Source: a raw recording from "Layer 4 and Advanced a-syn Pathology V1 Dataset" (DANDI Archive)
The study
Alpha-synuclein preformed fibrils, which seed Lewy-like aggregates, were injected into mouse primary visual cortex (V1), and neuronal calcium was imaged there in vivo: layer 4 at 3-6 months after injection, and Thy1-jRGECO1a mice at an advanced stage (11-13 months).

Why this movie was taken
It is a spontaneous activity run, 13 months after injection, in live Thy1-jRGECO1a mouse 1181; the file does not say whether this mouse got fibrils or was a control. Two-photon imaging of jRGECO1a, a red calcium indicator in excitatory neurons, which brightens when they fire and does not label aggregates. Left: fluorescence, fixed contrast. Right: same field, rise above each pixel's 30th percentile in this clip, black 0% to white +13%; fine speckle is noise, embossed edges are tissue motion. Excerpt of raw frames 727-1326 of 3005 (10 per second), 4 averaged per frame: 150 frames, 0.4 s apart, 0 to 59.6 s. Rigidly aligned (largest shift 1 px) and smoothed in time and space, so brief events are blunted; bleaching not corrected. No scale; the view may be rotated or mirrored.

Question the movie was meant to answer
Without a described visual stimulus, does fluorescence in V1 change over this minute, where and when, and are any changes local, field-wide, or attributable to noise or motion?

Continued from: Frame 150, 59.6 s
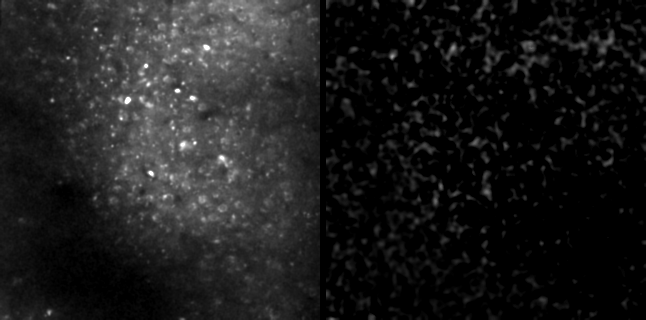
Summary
Excitatory neurons carry jRGECO1a, which brightens when spikes admit calcium and dims as pumps and exchangers remove it. Against this field of mostly quiet somata, one neuron probably fired early: its filled, stationary soma rose from 0.4 to 1.2 s to about 30% above baseline and nearly returned by 3.2 s. A second compact source at 8.4-10.4 s was brighter but travelled steadily across two or more of its own widths while the tissue stayed almost still, so it was probably a moving fluorescent body and not a firing soma.

The diffuse haze, possibly calcium in dendrites and axons, rose and fell repeatedly without clear somatic firing, notably around 1.6 (one corner, to 12%), 3.6, 8.4-10, 16.8 and 19.2, 26.4-27.2, 40.8, 44.8 and 48.8 s. Over the cluster these swings were only 1-3%. A patch at the field's edge began about 8% raised and faded over some 35 s; its smaller fluctuations followed the rest of the field.

The tissue also shifted in bouts, clearest near 1.2, 6.4-6.8, 16.0-16.8, 24.8, 42-46 and 49-50 s, giving bright cells paired edges. Average fluorescence fell by about 4% over the minute, more at the dim margins than in the cluster, so bleaching, slow drift or lower activity could all contribute.

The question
The movie answers partly. Fluorescence does change without a described stimulus. The one local change best explained by firing is the soma at 0.4-3.2 s. The compact source at 8.4-10.4 s is local but moving. The edge patch is the strongest part of a slow decline shared by most margins (0.0, 8.8 and 20.0 s, gone by about 35 s). Broad but uneven haze rises occur at 26.4-27.2 and 40-44.8 s. The 40.0 s onset is the best case for neuropil activity, because little sideways motion accompanies it. Paired edges at 0.0 and 45.2 s are motion, and the faint texture at 59.6 s is close to noise. Depth shifts and blood absorption cannot be excluded: in mouse V1, absorption changes move calcium-insensitive fluorescence by about 1% (PMC12119086), and other runs of this mouse show the same dim margins swinging by more than 10%. One mouse of unknown treatment says nothing about synuclein effects.

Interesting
1. Haze rises while somata stay quiet. Neuropil signals in mouse V1 are far more coherent across space than somatic ones (PMC5519560), so input may load fine processes without bringing many cells to threshold; smoothing may also hide weak spiking. Confidence is moderate that the rises are real, low that they are calcium. Unsmoothed traces from somata and neuropil, compared with a calcium-independent fluorophore and recorded running or pupil size, would test this.

2. The margins change most. The edge patch, the outer corner and the shadowed flank start raised, decline together and swing with the field, sometimes in step with tissue jumps. Slow focal drift or tilt is the simplest reading; confidence in a local neural cause is low. Volumetric imaging with a vessel dye would help.

3. The source at 8.4-10.4 s moves, slowing and rounding up as it goes. A cell in a vessel, another autofluorescent cell or debris are possible, and calcium spreading along a process is a weaker alternative. The raw 10-per-second frames, a second emission channel and a z-stack with labelled vessels at that site could separate them.

